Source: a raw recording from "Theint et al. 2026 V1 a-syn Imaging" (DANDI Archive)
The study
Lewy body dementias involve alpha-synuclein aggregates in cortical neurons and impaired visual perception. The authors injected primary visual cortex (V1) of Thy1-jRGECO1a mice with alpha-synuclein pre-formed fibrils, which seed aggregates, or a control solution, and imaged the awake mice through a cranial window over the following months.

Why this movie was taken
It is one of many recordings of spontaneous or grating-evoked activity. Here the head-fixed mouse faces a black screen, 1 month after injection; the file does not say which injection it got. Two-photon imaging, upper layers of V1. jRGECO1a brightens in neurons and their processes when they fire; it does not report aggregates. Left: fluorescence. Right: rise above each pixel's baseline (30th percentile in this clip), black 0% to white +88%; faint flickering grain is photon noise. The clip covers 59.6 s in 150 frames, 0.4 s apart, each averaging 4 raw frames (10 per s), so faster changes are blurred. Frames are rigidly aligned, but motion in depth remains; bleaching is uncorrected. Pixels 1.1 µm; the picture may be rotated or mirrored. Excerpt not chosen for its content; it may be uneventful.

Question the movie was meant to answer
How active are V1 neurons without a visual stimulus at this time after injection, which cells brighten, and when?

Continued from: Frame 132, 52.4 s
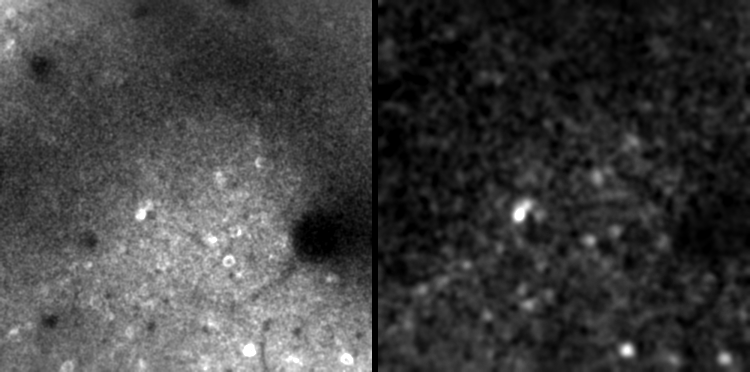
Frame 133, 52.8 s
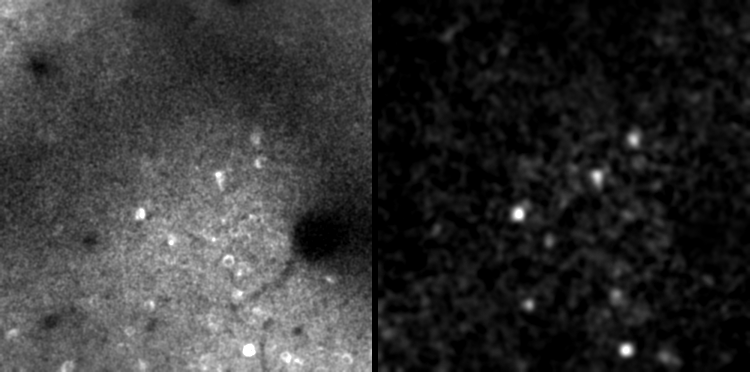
V1's shared activity falls back while a few neurons stay strongly active or strengthen, so the population event narrows to scattered cells. Neuropil drops from about 14% to 6% above its usual level within 0.4 s, probably as recurrent input or arousal declines. The imaging plane changes little between these frames, so most of the fall is activity.

The outer soma and the filled near-edge soma remain very bright, which with so fast a sensor means continued spiking. The outer soma's smaller partner fades sharply, which fits a separate cell with a shorter burst or a dendrite whose calcium has cleared.

Beyond the cluster, two somata strengthen as neuropil falls. One, already modestly raised, becomes filled with a short taper, perhaps its proximal dendrite; firing is likely in both. A soma near the near-edge corner on the vessel side loses its rise but keeps a ring, favouring calcium clearance. The strong cluster soma falls to about a third and shrinks to a speck, so it has probably stopped spiking, though the returning plane may also hide part of it.

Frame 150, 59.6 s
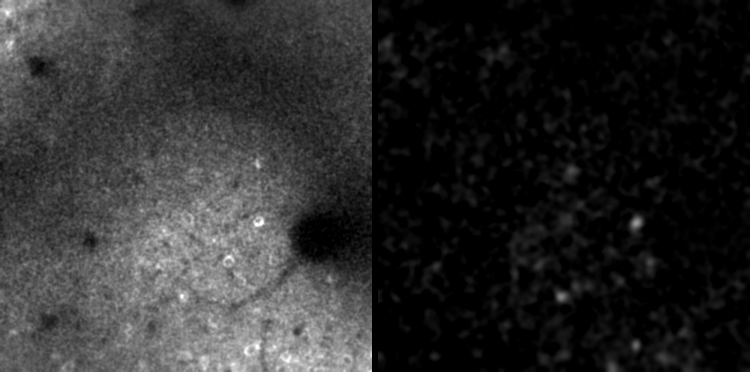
V1 works down through scattered bursts into its longest deep lull, probably as shared recurrent input or arousal ebbs. By 54.0 s the filled near-edge soma has become a dim ring in the same place, so its spike burst ended and calcium was cleared. The outer soma roughly halves in each frame until it merges with the haze, which also fits clearance. An inner neighbour, faint at 52.8 s, becomes filled and bright by 54.0 s. Other single cells follow at 55.2 and 56.0 s as neuropil sinks.

From 57.2 s neuropil lies mostly at or a few percent below its usual level, apart from a small rise at 58.0 s, yet a soma beside the large vessel is strongly active. It rises at 56.4 s, peaks at 57.6 s, falls to a dim ring by 58.4 s, and fires again at 58.8 s and at 59.6 s, with a near-complete return to rest at 59.2 s. The ring-shaped soma and small vessel stay visible throughout, so these are separate spike bursts in one cell that the summed signal barely reflects. Uncorrected bleaching may deepen the late lull by one to three percent, but neuropil's partial recovery at 59.6 s argues that it is not the whole cause. With the injection unknown, this sparse, shifting activity cannot be tied to alpha-synuclein.

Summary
V1's upper layers work here as a sparsely firing recurrent network. Spikes admit calcium, jRGECO1a brightens in the soma, and many small dendritic and axonal signals sum into the neuropil haze. The sensor halves in roughly 0.11-0.18 s in V1 of these mice (PMC6181368), so one burst fades within about a frame and longer rises imply continued spiking. With only a black screen ahead, recurrent, thalamic and arousal-related input probably drives the firing.

The largest event builds from 4.8 s, peaks at 5.6 s (neuropil about +22%, some 18 somata raised) and winds down by 8.8 s. A second, similar event runs from 50.0 to 50.8 s (about +17%) and rebounds at 52.4 s. Others come at 9.2-9.6, 26.4 (a local burst of about ten cells), 27.6-28.0 (field-wide), 35.6, 38.4 and 42.4 s. Neuropil lulls come near 0.8, 34.8, 43.6 and 48.8 s, the last the deepest, with a longer one at 57.2-59.2 s before slight recovery. The imaging plane is displaced clearly only during about 5.2-8.8 and 50.0-52.4 s, and slightly at 27.6-28.4 s; elsewhere it is steady, so most appearances and losses of cells are activity.

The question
The movie answers in good part. V1 neurons are active without a patterned stimulus, but sparsely: usually two or three somata stand well above baseline, about ten or more in the broad events. The best-supported rises are those in the steady plane: the cluster soma at 2.0-2.8 s, the group at 26.4 s, the outer and near-edge somata at 35.6-36.0 s, the group at 38.0-38.4 s and the vessel-side soma at 56.4-57.6, 58.8 and 59.6 s. Cells first seen at 5.6-8.8 and 50.0-52.0 s are less certain. Firing rates and exact onsets cannot be given, because of 0.4 s averaging and an uncalibrated sensor. Similar neuropil swells occur in this mouse at 2 months and in another mouse at 1 month, so they are not peculiar to this clip. No effect of alpha-synuclein can be judged from one animal with unknown injection.

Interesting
1. Groups of neurons seem to recur. Three strong cells of the 26.4 s burst fire together again at 38.0-38.4 s in the same plane, and much of the 5.6-7.2 s group returns at 50.0-50.8 s. Recurring ensembles are known in layer 2/3 (PMC8376248), but the second pair shares a displaced plane that may select the cells. Confidence is moderate for the first, lower for the second; longer volumetric recordings with shuffled controls would test it.

2. Somatic firing and neuropil partly separate: somata strengthen as neuropil falls at 16.4-17.6 s, several fire over flat neuropil at 20.4 s, and one bursts repeatedly in the lull after 56 s. Local output may not follow summed input closely, or the neuropil may reflect distant axons. Confidence is moderate; two-colour imaging of axons and somata would help.

3. The two largest activations, at 5.2-5.6 and 50.0 s, coincide with the only large depth shifts, while the 26.4 s burst has none. Movement could both displace the brain by micrometres (PMC7318612) and accompany arousal; running modulates about a quarter of layer 2/3 excitatory cells even in darkness (PMC5030095). At 4.8 s several cells fire before the shift, so activity is not all refocusing. Confidence is low to moderate; running and pupil recording, with a calcium-independent reference fluorophore, would separate these.

